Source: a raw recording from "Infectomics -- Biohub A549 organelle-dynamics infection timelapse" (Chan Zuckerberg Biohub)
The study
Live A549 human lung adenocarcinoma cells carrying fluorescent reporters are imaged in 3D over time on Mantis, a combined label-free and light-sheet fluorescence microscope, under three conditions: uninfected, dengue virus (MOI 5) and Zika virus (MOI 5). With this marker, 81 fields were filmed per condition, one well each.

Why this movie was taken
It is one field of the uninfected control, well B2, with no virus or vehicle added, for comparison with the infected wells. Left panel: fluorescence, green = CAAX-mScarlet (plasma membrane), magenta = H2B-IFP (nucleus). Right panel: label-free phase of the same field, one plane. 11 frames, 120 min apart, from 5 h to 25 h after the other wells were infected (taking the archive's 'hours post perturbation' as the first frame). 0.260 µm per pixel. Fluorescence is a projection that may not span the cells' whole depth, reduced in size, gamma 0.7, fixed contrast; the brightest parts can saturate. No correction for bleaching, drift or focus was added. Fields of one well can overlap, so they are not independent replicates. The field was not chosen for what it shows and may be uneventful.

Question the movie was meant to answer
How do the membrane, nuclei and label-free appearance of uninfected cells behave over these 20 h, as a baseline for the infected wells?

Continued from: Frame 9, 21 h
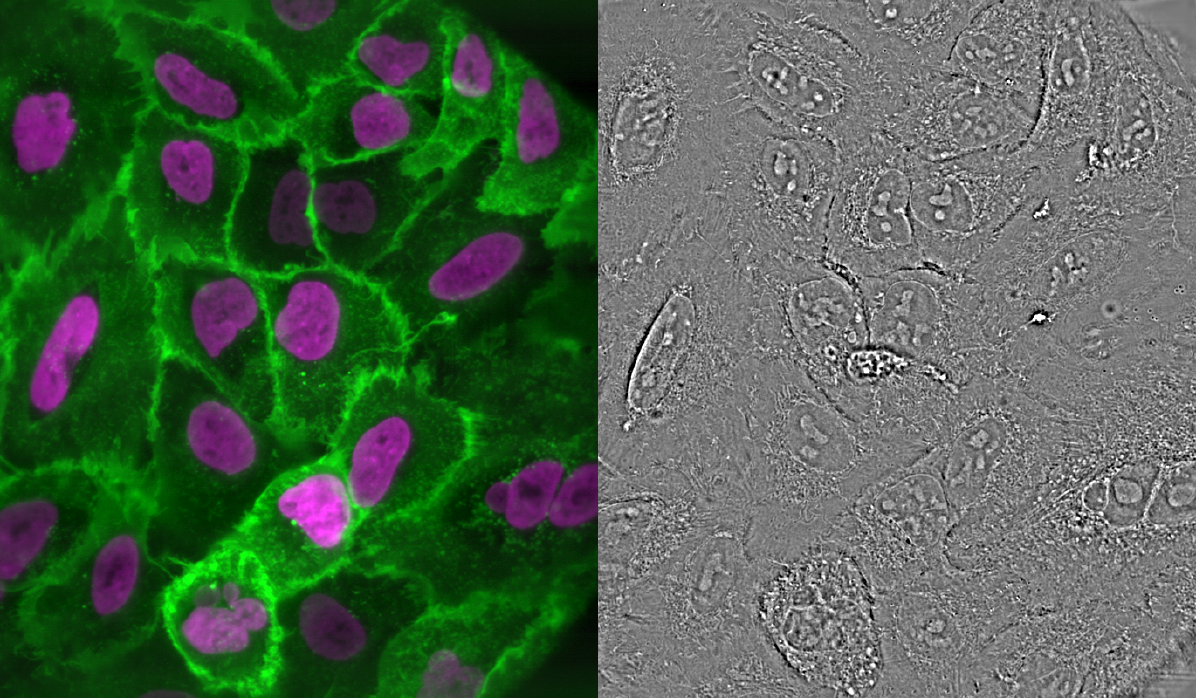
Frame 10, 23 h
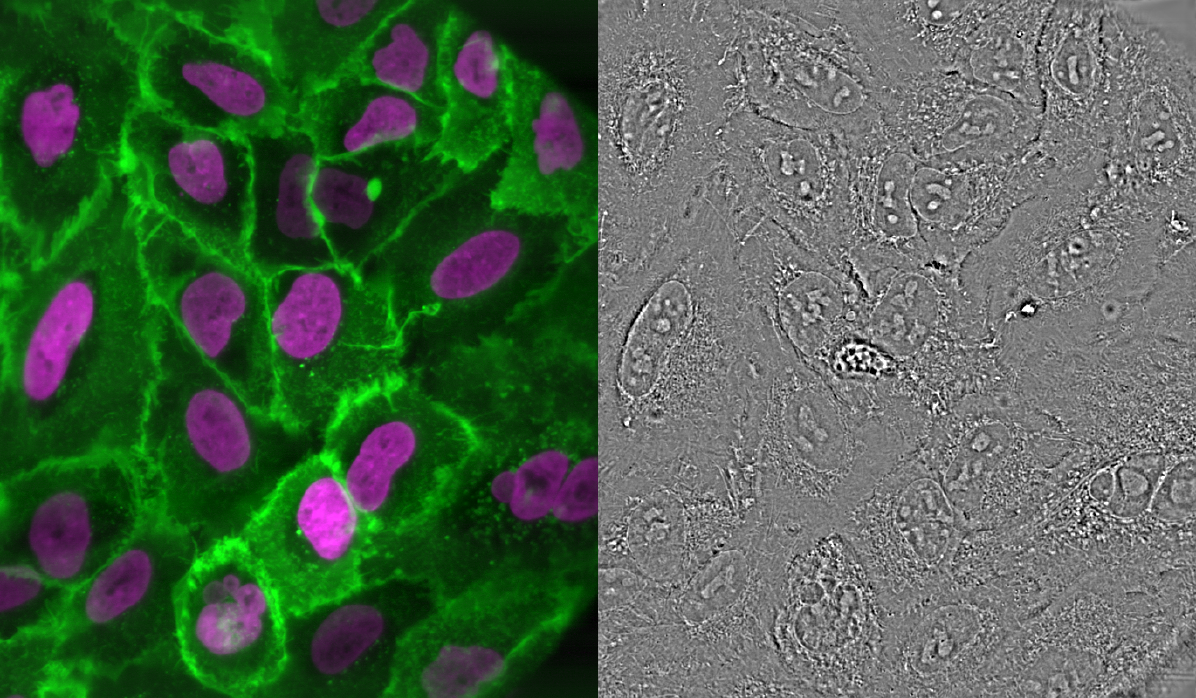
The uninfected sheet mostly remodels in place over these two hours, with no clear new mitosis or death. The bright-H2B nucleus, angular at 21 h, is now a smooth oval, and the long left nucleus loses most of its waist. Both cells stay flat and adherent, so these shapes are reversible, probably through shifting cytoskeletal load. The two upper-right nuclei remain separate, supporting the inferred division, though both are now more indented.

The lower-left cell's chromatin has gathered into a tighter cluster of rounded lobes and micronucleus-like bodies, and its phase body narrows. CAAX signal now overlies the cluster, perhaps from folded surface or internal membrane. Ten hours without resolution fits abnormal mitotic exit, but not yet death.

The collapsed compartment's remains retract into a compact bead cluster between the central cell and its left neighbour. Without a visible CAAX rim, engulfment remains unproven, and clearance is slow. A new bright CAAX body beside the upper dim pair could be a bleb or debris. The lower-left neighbour keeps crawling inward, with another cell following.

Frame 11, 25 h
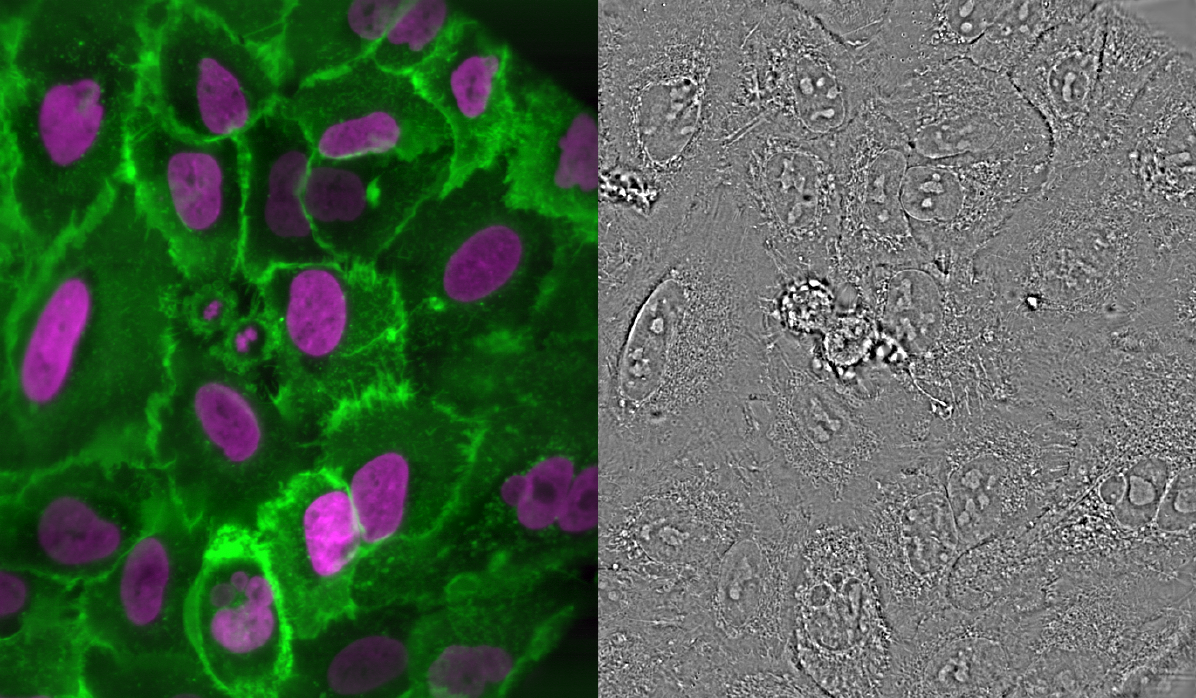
The central cell's left neighbour has rounded up and is most likely finishing mitosis. Its notched interphase nucleus at 23 h is gone, and in its place phase shows two rounded, blebbing bodies meeting at a narrow waist, each with one compact H2B clump. The clumps lie about 11 µm apart, parallel to each other and square across the axis joining the bodies, as expected of two chromosome sets in late anaphase or telophase; blebbing is common at this stage. Together they show only about a fifth of the lost nucleus's H2B. Limited imaging depth probably explains this, because the cells that rounded at 7 and 11 h also looked chromatin-poor and then respread with large nuclei. Apoptotic fragmentation would rarely give such a symmetrical pair, but this last frame cannot show whether two nuclei re-form.

Neighbours remain flat and adherent. Bead-like remains persist beside the bodies, so the earlier collapse is still uncleared. The lower-left cell keeps its lobed chromatin and thick CAAX rim, and the multinucleate cell remains undivided. Uninfected cells therefore produce rounding, blebbing, abnormal nuclei and debris, none of which alone signals infection.

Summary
A549 cells hold a loose, nearly closed sheet by adhesion, crawling and division, while their nuclei deform and recover. At 5 h most cells were flat, with varied H2B levels, some lobed nuclei and one multinucleate cell. A blebbing, two-lobed cell at 7 h was probably in mitosis: by 9 h an adherent, bright-H2B cell with one nucleus and an H2B-free compartment occupied its site. New nuclear pairs at 9 h suggest about three divisions, including the dim-H2B pair. One division ran from separating chromosome sets at 13 h to two daughters at 15 h; another ran from prophase at 19 h to two daughters by 21 h. The lower-left cell rounded at 11 h, then kept one lobed nucleus with small chromatin bodies from 13 h to the end. The H2B-free compartment, probably an anucleate fragment, rounded by 15 h, stretched by 17 h and collapsed by 19 h, leaving slowly cleared remains. At 25 h, two compact bodies with parallel H2B clumps are most likely telophase. The multinucleate cell never visibly divided.

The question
The movie answers this partly. Through 25 h most uninfected cells stay spread, with smooth or reversibly indented nuclei, visible nucleoli and shifting CAAX-rich borders. Yet rounding with blebbing (7, 11 and 25 h), division (13 to 15 h, 19 to 21 h) and granular collapse of a fragment (19 h) also arise without added virus, alongside stable multinucleation (5 to 25 h). No nucleated cell is shown to die. None of these features alone identifies infection, and in Zika-infected A549 cells at MOI 1 the rounding-linked impedance drop began only around 24 h (PMC9431523). H2B falls in nearly all nuclei, most steeply between 5 and 7 h, by about 40% or more in the undividing multinucleate cell, and then more slowly, while CAAX fades by about a quarter over the movie. Bleaching is the likeliest cause, so raw intensities should not be compared over time. Two-hour sampling and limited imaging depth, which hides chromosomes in rounded cells, leave several fates unresolved. One field cannot give baseline rates or show what infection changes; that needs other wells.

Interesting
The lower-left cell may have left mitosis without dividing: after rounding at 11 h, its single lobed nucleus and small chromatin bodies persist. In RPE-1 cells, mitotic slippage gives one deformed nucleus whereas failed cytokinesis gives two (PMC13672370), which favours slippage here. I am moderately confident of abnormal exit, but not of mitosis itself. Imaging every few minutes through the full depth, then lamin, cGAS and DNA-content staining, would test slippage and micronucleus rupture.

The bright-H2B cell may have kept its chromatin in one lobe and shed an anucleate one, which survived about 12 h before collapsing. The link through 9 h is likely, but its mechanism is a guess; full-depth imaging of chromosomes and the midbody would test it.

Neighbouring interphase nuclei gain and lose notches, waists and a bud within hours, especially from 17 to 23 h. Reversibility is well supported; changing cytoskeletal load is only probable. Actin and lamin A/C imaging with traction measurements, then mild myosin inhibition or LINC-complex disruption, would test it.

